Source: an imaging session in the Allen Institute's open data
# A motor cortex neuron that faltered, and an easier task that hid it

For eighteen minutes, one neuron in a mouse's motor cortex controlled a water spout. When the cell fired, the spout moved towards the mouth. Neurons given this job usually become more active as the mouse learns. This one was at its best in the first six minutes, and then it faltered.

The threshold for moving the spout was lowered and the rewards came back, so the score alone suggests a recovery. The neuron recovered far less. Noise in the measurement was now carrying the spout most of the way, and the cell typically joined in for the last half second. Around it, most cells had slid back towards their resting activity. Its fastest trials came after it had gone on firing beyond the previous reward, in spells that lasted up to 22 seconds.

## The circuit and the task

The cells lie 125 µm deep in primary motor cortex, in the upper part of layer 2/3. Excitatory neurons in this layer combine sensory and other long-range input, excite one another, and feed the deeper cells that send commands out of the cortex. In this adult female mouse they made the calcium indicator GCaMP6s, which brightens when a cell fires. Activity is given as ΔF/F, the fractional rise above baseline brightness. Twenty-four hand-picked cells were followed at about 19 frames per second.

One of them, the conditioned neuron, drove the spout, or port. Each trial began with the port withdrawing and a sound cue. Whenever the neuron's brightness exceeded a threshold, the port stepped forward, faster for a brighter signal. Nine steps, about 6 mm, within ten seconds made a hit, and a lick then released water. The next trial could not begin until the signal had stayed below threshold for half a second. In published work on this task, the conditioned neuron's activity roughly doubled over 40 trials while most neighbours changed little (Daie and colleagues, 2026, bioRxiv preprint).

Two things set this session apart. Minutes earlier, the mouse had won 22 of 24 trials in a median of 1.5 s, probably with a different neuron, so it came to these 72 trials fresh from an easy success. Also, every trial ended with a pulse of blue light, typically 2.3 s long, during which the cells could not be seen. The mouse had received an unnamed virus, so the light was probably optogenetic stimulation, but the records do not say of what. Similar interruptions occurred in two of three rest periods recorded beforehand, which gives a comparison without the task.

Brightness peaks in the conditioned neuron preceded port steps by about one frame throughout, confirming both the timing and which cell was in control. All measurements below come from this one session.

## 1. The neuron lost its readiness to burst, but kept its strength

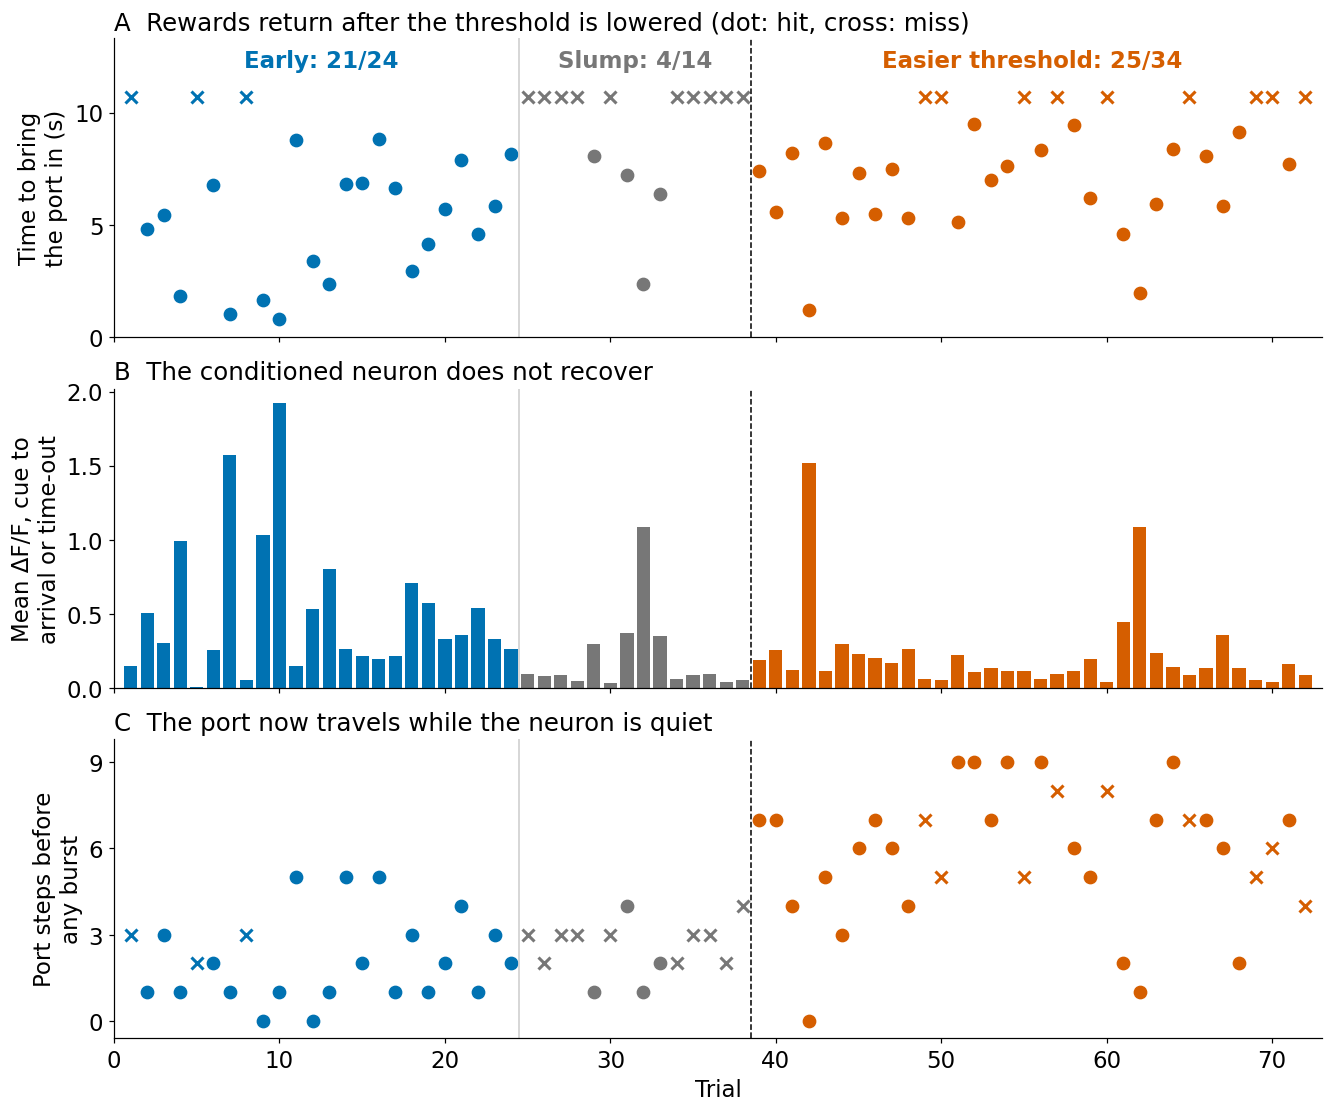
The session falls into three stretches, divided here after the fact. The mouse won 21 of the first 24 trials. It then slumped, winning 4 of 14. From trial 39, with the easier threshold, it won 25 of 34, counting an interrupted last trial as a miss. The conditioned neuron's mean activity followed the fall and not the recovery. Its ΔF/F while the port was under its control averaged 0.51, 0.20 and 0.22 per trial in the three stretches. None of the 24 cells grew significantly more active over the session in the second before the port arrived.

The neuron worked in bursts, meaning rises above 0.7 ΔF/F sustained for about a third of a second. It burst on 48 of 50 hits and on only 2 of 22 misses. What changed was how readily a burst began. With the port still far away, bursts started at 0.16 per second in the early trials, 0.03 in the slump and 0.04 afterwards. Over the whole approach the rates were 0.22, 0.03 and 0.08, which hints at a partial recovery (p = 0.13). The size of bursts held up: the median peak on hits was 2.3, 3.1 and 2.1 ΔF/F.

A cell that had bleached or drifted out of focus would give smaller signals, and this cell's baseline dimmed by only about a tenth. The mouse also still drank eagerly. In all three stretches it licked about 0.1 s after the port arrived and made about 16 licks in the next two seconds. The likeliest explanation is that the input which launches a burst became rarer, while the cell's ability to answer that input stayed intact.

## 2. Noise did much of the work of restoring the rewards

Even a quiet cell flickers under the microscope, because each frame collects few photons. The original threshold stood two standard deviations of this flicker above the neuron's quiet level, and 3% of quiet frames crossed it. The new threshold stood one standard deviation above, and 15% crossed. A single bright frame could trigger a step.

The port therefore began to creep forward by itself. On missed trials it took a median of three steps under the old threshold and seven under the new one. In a simulation of the port fed only with shuffled quiet frames, it never arrived under the old threshold. Under the new one it arrived on a third to over half of trials, depending on the exact stepping rule.

The neuron still mattered, since most late hits ended in a burst. Replayed through the old threshold, its activity would have completed only 3 of the 25 late hits by the same moment. About 17 would have finished within another second, although that extra firing may have depended on the water. Conversely, the slump's activity, replayed through the new threshold, would have won about 7 of 14 trials instead of 4. The threshold alone thus explains roughly half of the rise from 29% to 74% success. More frequent bursts, or chance, supplied the rest.

## 3. The burst came later in the port's approach

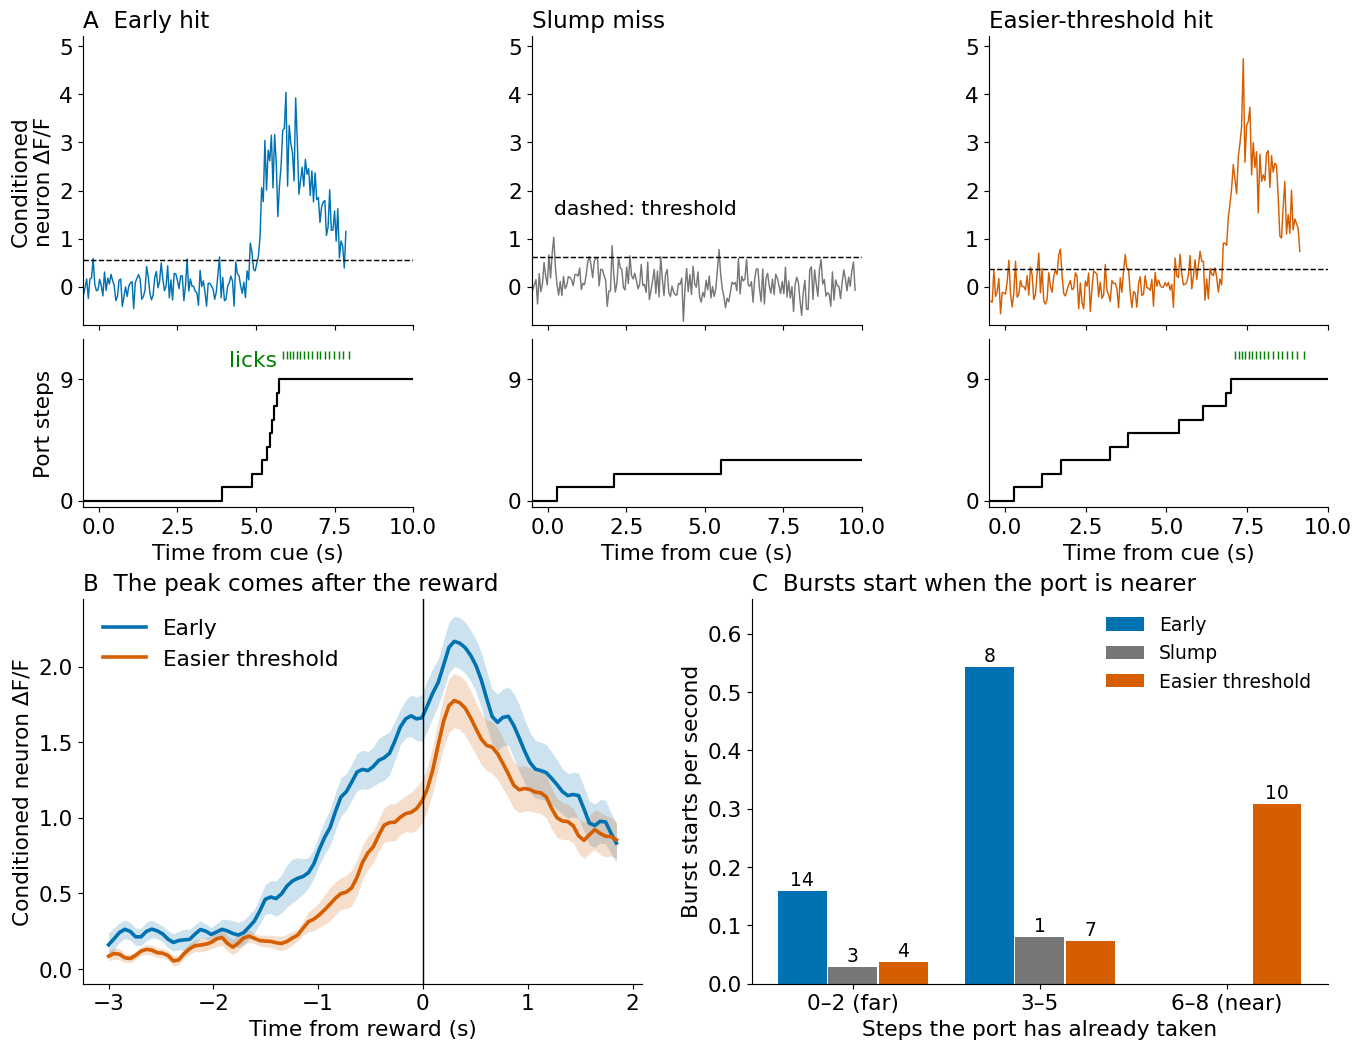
In early hits the burst began after a median of two steps and drove the remaining seven. It led the port's arrival by 1.0 s. Under the easier threshold it began after a median of six steps and led by about half a second. Much of this shift is built in, since a creeping port leaves a burst fewer steps to drive. On at least five late hits the port arrived before any burst at all, and on about half of those the neuron burst afterwards. The cell that was meant to cause the arrival was sometimes following it.

The creeping port offers a rough test of whether nearness itself recruits the cell. In the late trials, bursts started at 0.04 per second with the port far, 0.07 at middle distance and 0.31 within three steps of the goal. (Numbers above the bars count bursts.) Across the session, position predicted a burst even after allowing for time since the cue (p < 0.001).

One reading is a feedback loop through the outside world. The neuron moves the port, the mouse senses it coming and prepares to drink, and that preparation excites the neuron further. Such a loop would explain why trials tend to end in a sudden rush. There is a precedent in higher visual cortex, where responses to a brain-controlled cursor are boosted most as it nears the goal (Clancy and Mrsic-Flogel, 2021, Neuron).

One result counts against this reading. Weak activity often preceded a burst, and weak activity also moves the port. Allowing for it removed much of the effect of position, and left no reliable effect in the late trials taken alone. The loop remains a hypothesis. Testing it would require moving the port independently of the cell.

## 4. The neuron peaked just after the water came, and its neighbours then subsided

The conditioned neuron fired once more as the water arrived. Its signal rose by a further 0.58 ΔF/F around the first rewarded lick and peaked a median of 0.32 s after it. The peak followed the reward on 36 of 50 hits. Some lag is expected, because the indicator rises slowly and the burst itself brings the port in. The signal then faded with a time constant of about 1.8 s, against 0.8 to 1.8 s when the cell fell quiet between trials. Its brightness during drinking was therefore probably mostly afterglow.

Six neighbours also ramped up in the second before arrival, by more than time-shifted traces would give by chance. Drinking then split the population. Between one and two seconds after reward, 13 of the 24 cells had fallen below their level just before it, and two had clearly risen. The neighbours' average went from 0.31 ΔF/F in mid-trial to 0.44 just before reward, and down to 0.28 during drinking.

Licking alone does not explain the conditioned neuron. On three late hits the mouse made its usual 15 or 16 licks while the cell stayed below 0.4 ΔF/F. A plausible guess is that the neuron belongs to a group tied to some posture or forelimb movement that usually accompanies meeting the port. Such a cell could earn rewards from the first trials without any new learning. The video of the mouse was not available, so the action cannot be named.

## 5. The task roused most cells and quietened three, and the change partly wore off

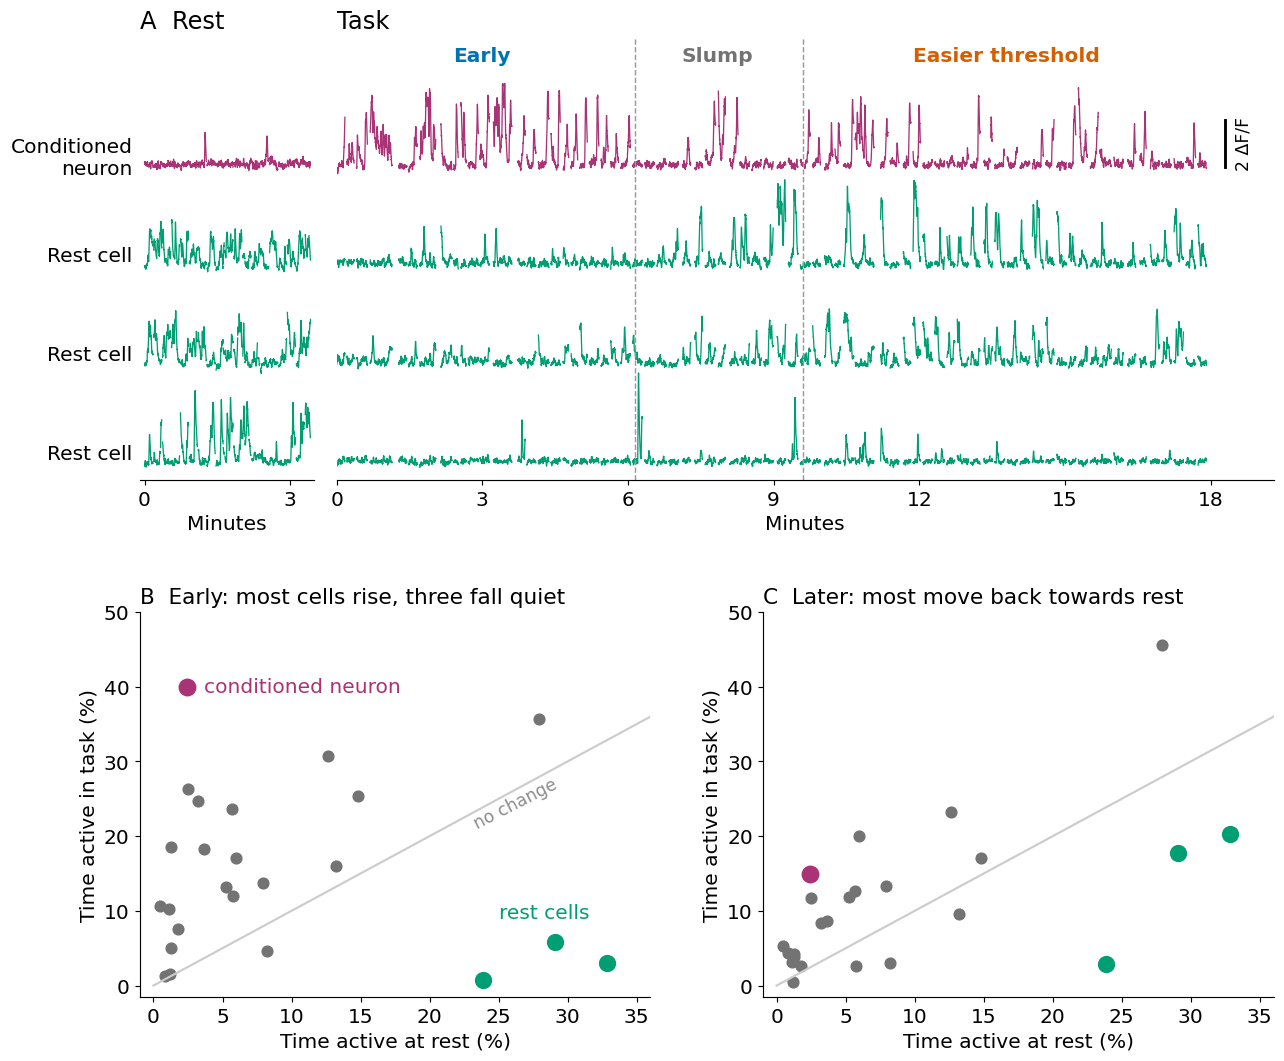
At rest the circuit was sparse. The median cell was active, meaning above 0.7 ΔF/F, for 5% of the time. It produced about three calcium events a minute, each a little over a second wide. In the task it produced 5.5 a minute. Pairs of cells were only weakly coupled, with a median correlation of 0.07.

The start of the task did more than raise activity. The conditioned neuron had been active for 2% of rest, ranking 17th of 24. In the early trials it ranked first, at 39% of the time, or 17% counting only the periods when it could move the port. Its events went from 1.4 a minute at rest to 6.5 over the whole task, and about doubled in height.

Three "rest cells" did the opposite. They were the three busiest cells in the first rest period and stayed busy in the other two. Overall they were active for 32%, 29% and 23% of rest. In the early trials these figures fell to 3%, 6% and 1%. A fourth cell, just as busy at rest, instead climbed from 28% to 36%, and later to 46%.

From the slump onwards, two of the three came back, to 20% and 17%. The third stayed nearly silent. The ranking of cells by activity was consistent between rest periods, with rank correlations of about 0.7. Its correlation with rest was just 0.12 in the early trials, then 0.69 in the slump and 0.54 under the easier threshold. That reshuffle came almost entirely from the rest cells and the conditioned neuron. The other twenty largely kept their order (0.57 early, 0.62 later) and changed in level. Their median time active went from 4% at rest to 15% in the early trials and back to 9%, with 17 of the 20 declining. The return of rewards did not bring back the early pattern.

This looks like a change of brain state. In deeper layers of mouse motor cortex, movement suppresses some neurons and enhances others, and the enhancement depends on noradrenaline (Schiemann and colleagues, 2015, Cell Reports). A decline in arousal, thirst or bodily effort could similarly release the rest cells and withdraw drive from the conditioned neuron. That is a guess, since none of these was measured. Nothing shows that the rest cells caused the failures: their activity around the cue did not distinguish later hits from misses.

## 6. After some rewards the neuron kept firing, and the next trial was fast

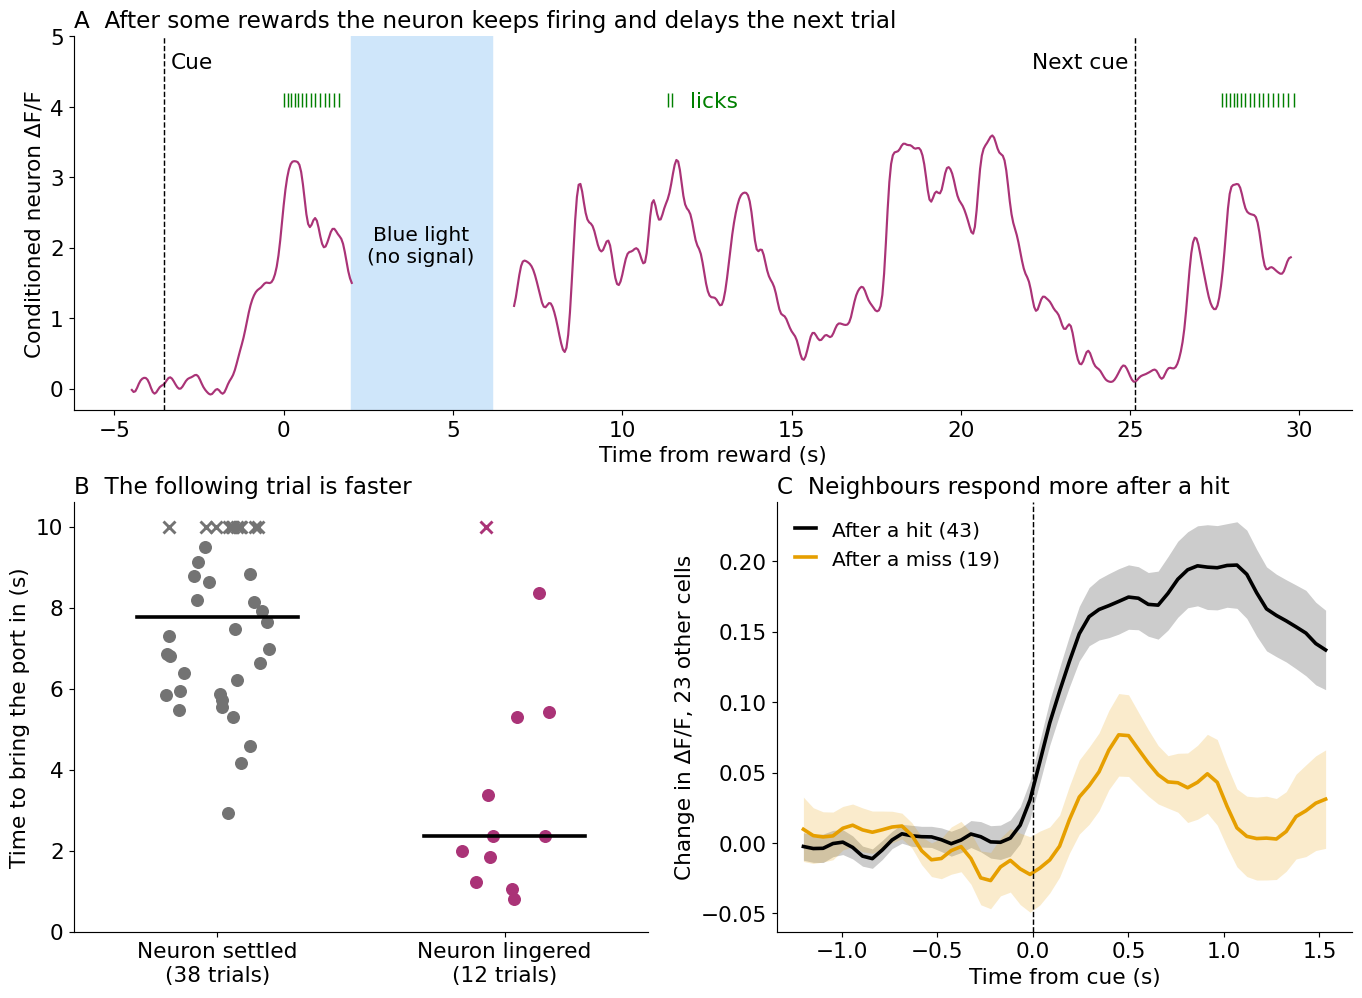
Because each trial waited for the neuron to go quiet, the cell could hold up the task. The shortest possible wait after the light pulse was 1.5 s. The neuron stretched it beyond 3 s after 12 of 50 hits and after none of 21 completed misses. Four times it held out for 15 to 22 s, averaging 1.3 to 1.8 ΔF/F. These spells contained repeated fresh rises, so they were not the fading glow of one burst. The mouse licked only two to six times during each, and the neighbours' average stayed near its usual level between trials.

Lingering delayed the next trial, but that trial then went much better. The port arrived in a median of 2.4 s, against 7.8 s after other hits, counting misses as ten seconds (p = 0.0002). Leftover calcium was not the whole reason. An advantage of about 3 s remained after allowing for the cell's brightness just before the cue and for the trial's place in the session. The pattern rests on twelve trials and was not predicted in advance. On six of them the cell was bursting again within 0.3 s of the cue, against one of the other 38. The remaining six were not reliably faster (5.4 s).

The neuron, or whatever drives it, seems to enter an active state that outlasts a reward by many seconds. A half-second lull was enough to launch the next trial, so the fastest trials may simply have begun before the spell was over. Recurrent excitation could hold such a state. So could a sustained posture, since the port stays at the mouth throughout the wait. In the published task, too, stronger conditioned activity lengthened the gaps between trials, and population activity before a trial predicted performance (Daie and colleagues, 2026).

The blue light is an obvious suspect, but it was not sufficient. It also followed every miss. Across 25 presumed pulses at rest, the conditioned neuron's mean change was zero, and no cell changed significantly. Pulses in the task ranged from about 1 to 6 s, and their length was unrelated to the wait that followed a hit. An effect that needs light and recent firing together cannot be excluded.

## 7. The neighbours answered the start of a trial mainly after a success

Sixteen of the 23 neighbours brightened in the second after the cue. Their response depended on what had just happened. Averaged over all 23, it was 0.18 ΔF/F after a hit and 0.05 after a miss, from similar starting levels. The difference held after allowing for trial number (p = 0.0005). At the same delay after a light pulse at rest, there was no rise. Even the five least active cells rose by 0.11 after hits, so part of the response probably comes from surrounding fibres.

The response also faded. After hits it was 0.25 in the early trials and 0.11 under the easier threshold. The conditioned neuron had a small response of its own early on, about 0.2, mostly on trials that followed its lingering. It had no reliable one from the slump onwards.

The sound was the same on every trial, so the sound alone cannot account for this. The circuit may carry a memory of the last outcome. A simpler explanation is that after a hit the port is pulled away from the mouth itself, a stronger sensory event that probably provokes a movement. In keeping with this, the rise after a hit was already beginning when the sound came. Its size did not predict whether the new trial would be won.

## What the session suggests

The conditioned neuron's best period coincided with a wider state of the circuit, in which the rest cells were quiet, the neighbours answered the start of each trial, and bursts came easily. That state was present from the first minutes and had weakened after about six. Lowering the threshold restored the water without restoring the state. Why it faded is unknown. No trials were run without the blue light, so a slowly building effect of the light cannot be told apart from waning effort.

These are 24 selected cells in one mouse. Each signal includes some light from surrounding fibres, but shared light cannot easily explain cells moving in opposite directions, or one cell firing for 20 s while its neighbours' average stays flat. Brain motion, sampled every two seconds, correlated only weakly with the conditioned neuron (0.19 at most). The tissue shifted about 2 µm sideways around rewards and about as much in depth between early and late trials, little beside the width of a cell. The mouse sat in a tube, so running was not a factor, but smaller movements may well be how it controlled the cell.

